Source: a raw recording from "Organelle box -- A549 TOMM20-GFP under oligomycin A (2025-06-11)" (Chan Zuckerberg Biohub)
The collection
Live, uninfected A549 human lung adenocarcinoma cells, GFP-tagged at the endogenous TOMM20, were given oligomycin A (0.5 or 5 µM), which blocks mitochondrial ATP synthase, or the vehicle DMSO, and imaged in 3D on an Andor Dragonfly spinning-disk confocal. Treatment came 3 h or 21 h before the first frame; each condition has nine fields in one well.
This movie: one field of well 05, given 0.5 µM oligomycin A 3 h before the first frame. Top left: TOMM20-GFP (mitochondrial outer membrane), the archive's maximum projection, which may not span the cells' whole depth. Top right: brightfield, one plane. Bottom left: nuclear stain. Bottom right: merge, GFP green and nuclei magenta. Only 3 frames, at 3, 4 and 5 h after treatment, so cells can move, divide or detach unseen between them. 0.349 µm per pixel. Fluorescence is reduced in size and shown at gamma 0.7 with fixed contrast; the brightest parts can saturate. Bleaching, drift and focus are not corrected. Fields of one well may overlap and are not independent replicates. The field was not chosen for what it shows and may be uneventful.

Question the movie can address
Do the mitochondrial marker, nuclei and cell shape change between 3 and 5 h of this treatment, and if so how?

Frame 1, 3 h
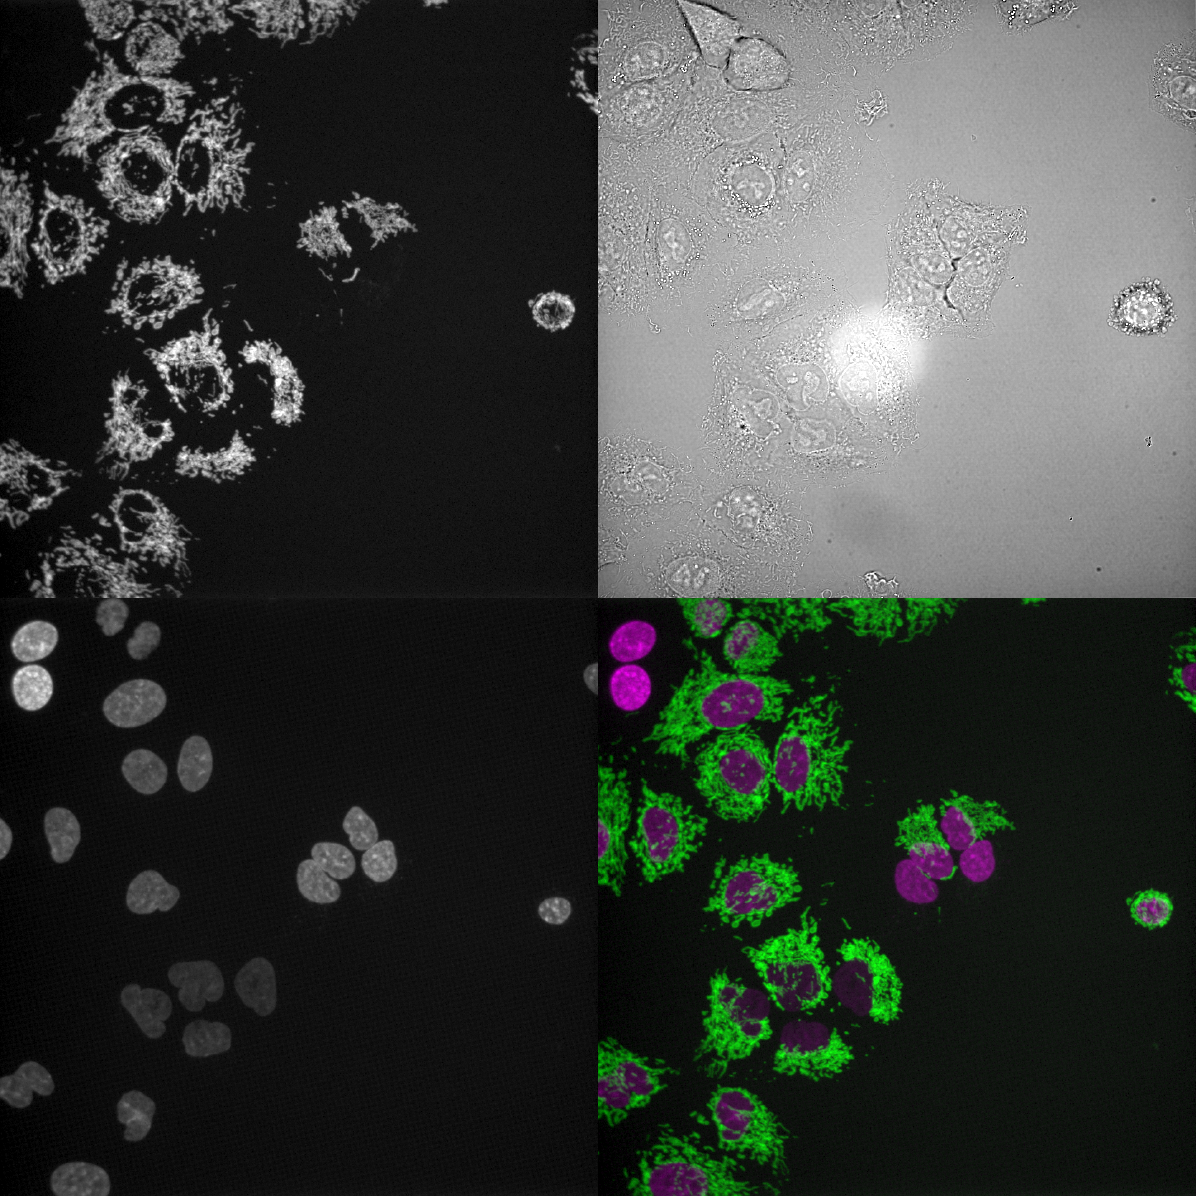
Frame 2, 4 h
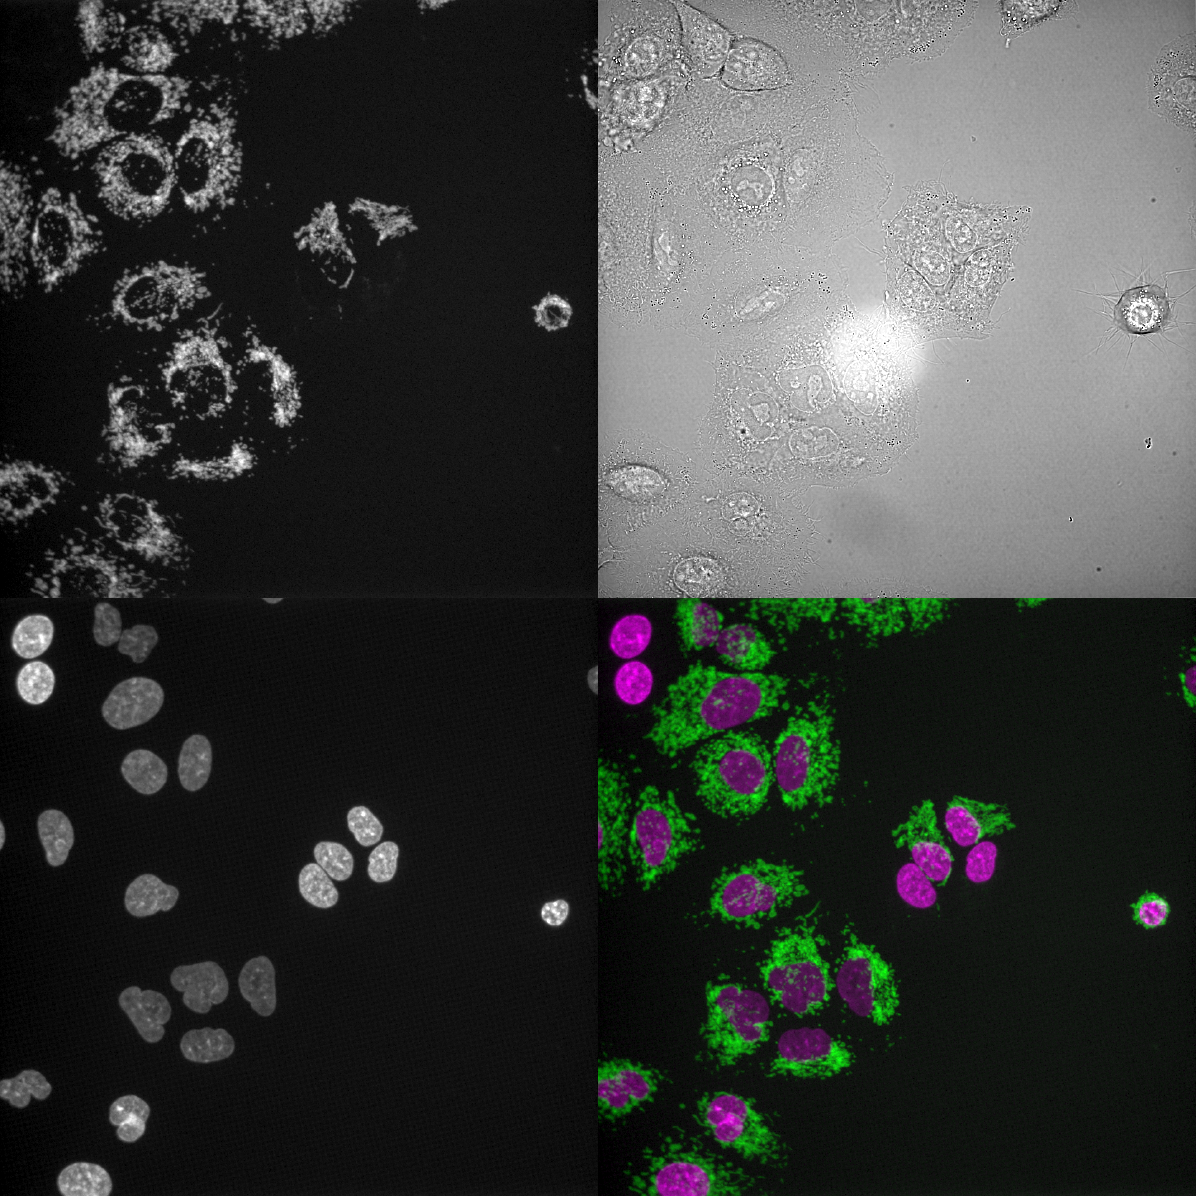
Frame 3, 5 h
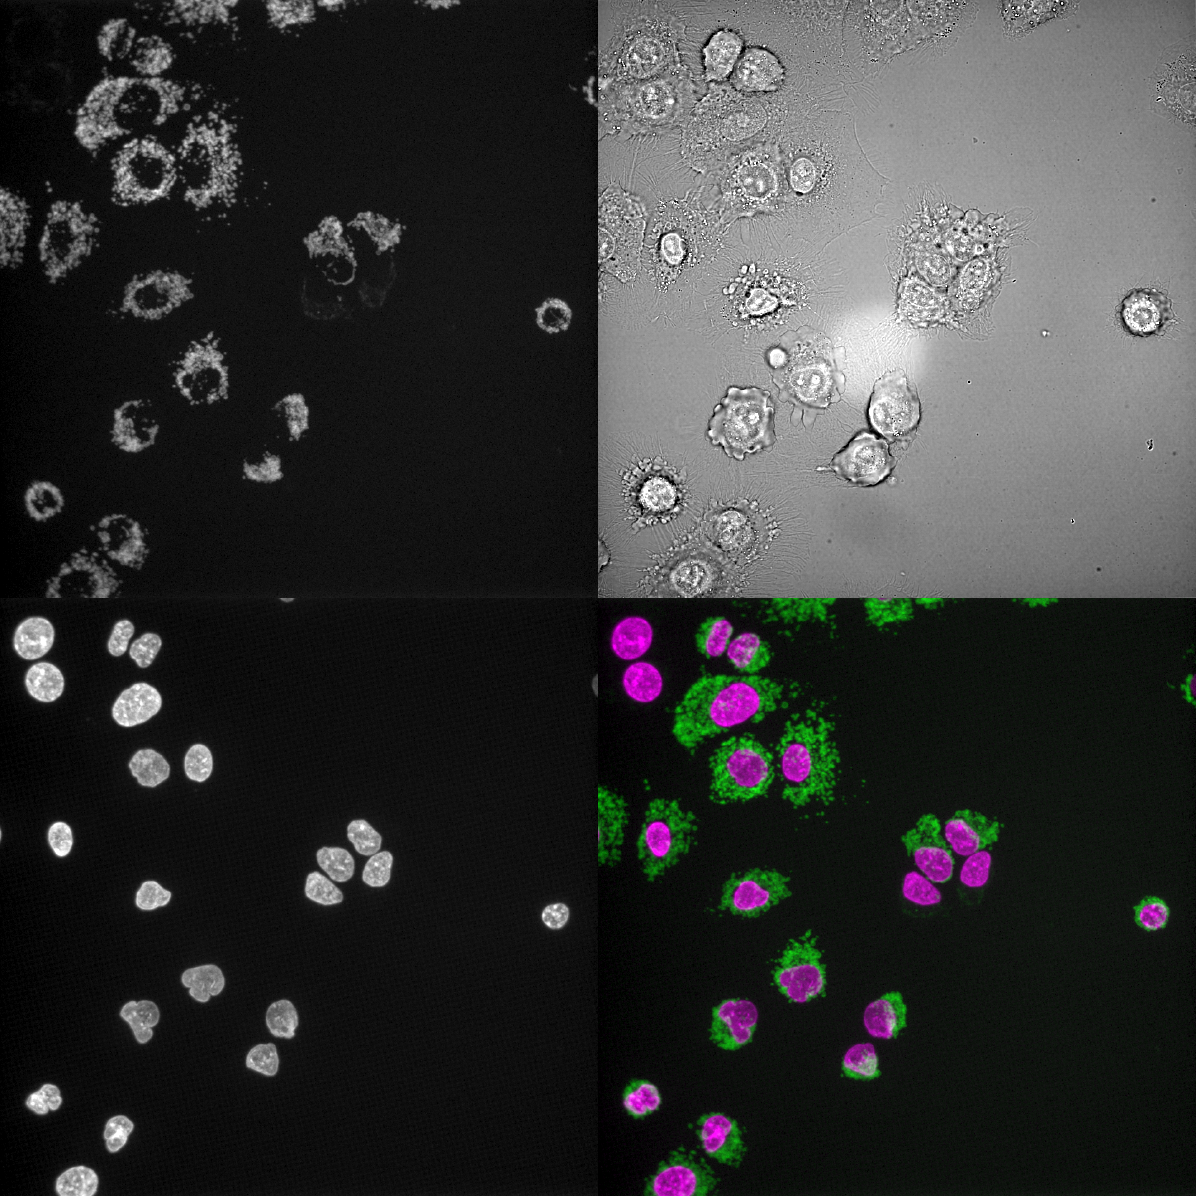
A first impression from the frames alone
One cell group takes up stain early but shortens its mitochondria late. Seen: all four nuclei brighten clearly by 4 h and rise little more by 5 h, whereas the two well-tagged cells keep tubules at 4 h and shorten them only by 5 h. Elsewhere most mitochondria are already short at 4 h, and many nuclei brighten further at 5 h. Inference: nuclear staining and network shortening may have different triggers, and contact or shared ancestry may set the order.

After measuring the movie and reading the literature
Dye uptake and mitochondrial breakup follow separate clocks
In lung cancer cells given oligomycin, the rise in nuclear dye and the shortening of mitochondria can come in either order: 16 of 58 scored cells had brightened but still had threadlike mitochondria at 4 h, while in another field 15 of 17 had short mitochondria before any clear rise in dye.

What could not be tested comes first: no ATP, efflux, leak or lineage readout, no raw z-stacks, three hourly frames, and one well at this dose and time. Causes below are inferred.

Oligomycin blocks mitochondrial ATP synthase. Between 3 and 5 h nuclei take up more stain and mitochondria shorten. The first reader noticed an isolated four-cell group with an unusual order.

The stain half holds. All four nuclei gain 39-92% in integrated signal by 4 h and lose 9-19% by 5 h, with almost no saturation; 8 of 13 other tracked nuclei still gain 30% or more after 4 h. Three outside cells also rise early, and 12 of 17 nuclei end within 420-530 units, so the group probably reaches a plateau sooner.

The mitochondrial half rests on two tagged cells. One clearly keeps tubules at 4 h, the other is mixed, and both are rounded at 5 h; most neighbours are granular at 4 h. An automated score supports only one of the two. The projection may not span the cells and these cells are dim, so a focus effect remains possible here.

Across four fields, 16 of 58 scored cells had brightened by 4 h yet were scored tubular, 11 of them in field 000001, including six of one touching colony. In field 002000 the order reverses: 15 of 17 cells were scored short, and none of 17 nuclei had gained more than 20%. So the two changes are separable. DMSO nuclei stay flat to 4 h and 5 uM nuclei are bright at 3 h, though DMSO shape metrics also drift slightly.

Whether early staining goes with delayed shortening is only a lead. A first visual score gave 16 of 23 against 4 of 35; rescoring small rotated tiles gave 17 of 24 against 10 of 35, falling to rho 0.31 without the two conspicuous groups and carried mainly by 000001. Automated metrics show no link, and the opposite in 002000.

Neighbours share stain timing without the index group (17 pairs, p 0.0005). Ancestry, contact and local conditions all predict this; lone cells stain early too, so contact is not required.

The likeliest account joins two known effects: oligomycin restores Hoechst retention in ABCG2-expressing cells (PMC8121950, a check, the nearest paper opened), and complex V inhibitors fragment mitochondria (PMC10247858). A549 cells vary in efflux (PMC5113006). Leak is the main alternative for the dye. What is left as new is the per-cell order, absent from the record and not found in nine literature searches.

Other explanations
A. Early energy collapse stalls fission, so stain-early cells keep tubules. For: first visual score 16 of 23 early vs 4 of 35 other cells, rho 0.62; rescored small tiles 17 of 24 vs 10 of 35, rho 0.49. Against: rescored rho falls to 0.31 without the two conspicuous groups, and with stain level or 3-4 h rise it is then not significant (0.17, 0.18); 44 clusters give 0.34 (p 0.02) for completion but 0.24 (p 0.12) for level; only 000001 is significant alone, 002000 is -0.06. Automated shape change shows no link (rho 0.11, p 0.42) and in 002000 the opposite (more stain, shorter; rho 0.73). About 0.18.
B. Membrane leak in dying cells causes the dye rise. For: retraction and blebbing at 5 h. Against: the group is flat and spread at 4 h when already bright. About 0.25.
C. Focus, thickness, GFP level or limited projection makes dense or dim networks look tubular. For: the projection may not span the cell, the group's cells are dim. Against: discrete tubules in spread cells of 000001 at 4 h. Cannot be excluded for the index group. About 0.2.
D. Chance plus picking one group. Against: the colony in 000001. For: one well, few groups. About 0.15.
E. Lamp, gain or bleaching drift: neighbours in one frame differ and DMSO is nearly flat at 4 h. Under 0.05.
F. Contact is required: lone cells (554,312) and, in 000001, (188,265) also stain early. Under 0.1.

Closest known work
Nearest: PMC8121950 (opened, passages): oligomycin restores Hoechst 33342 accumulation in 293T-ABCG2 cells and doxorubicin in NCI/ADR-RES cells, without loss of viability. Same: drug and dye retention. Differs: other cells, fixed-time readout, no mitochondrial shape or per-cell order.
PMC10247858 (opened, passages): complex V inhibitors including oligomycin fragment HepG2 mitochondria, with OPA1 cleavage. Same: fragmentation. Differs: no pairing with dye uptake in the passages read.
PMC5113006 (opened, passages): A549 Hoechst side population varies with ABCG2; clones regenerate both states. Differs: no oligomycin, mitochondria or spatial groups.
PMC7900713 (abstract only): heritable metabolic states in single breast cancer cells. PMC5680571 (abstract only): DRP1 fission uses GTP and actin.
Left as new: only the cell-by-cell order of the two changes, and dye timing shared by neighbours.

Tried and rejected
Object length, skeleton length and Hessian blob/tube metrics: dense networks merge, object length is not monotonic, and the metrics disagree with visual scores. They gave no link with stain (rho 0.11) and no clustering of shape change (p 0.54-0.71); these nulls are reported but not counted as evidence of absence. Visual scoring passed a calibration (mean 2.6, 1.28, 0.53 at 3, 4, 5 h), but it is one rater who had seen the movies and recognised some cells. Clustering of first scores (p 0.0003) is not used: crops of neighbours overlap. The rescored small rotated tiles weakened the link, and can include a neighbour's mitochondria. 'Stain completion' uses the 5 h value and counts some nuclei that never rose. The fall of stain after a high 4 h level (rho -0.63, drug; +0.64, DMSO) is partly built into the ratio. DMSO clustering had 7 pairs (4-5 h rise p 0.025; level and 3-4 h rise not significant), so drug-specific clustering is not shown.

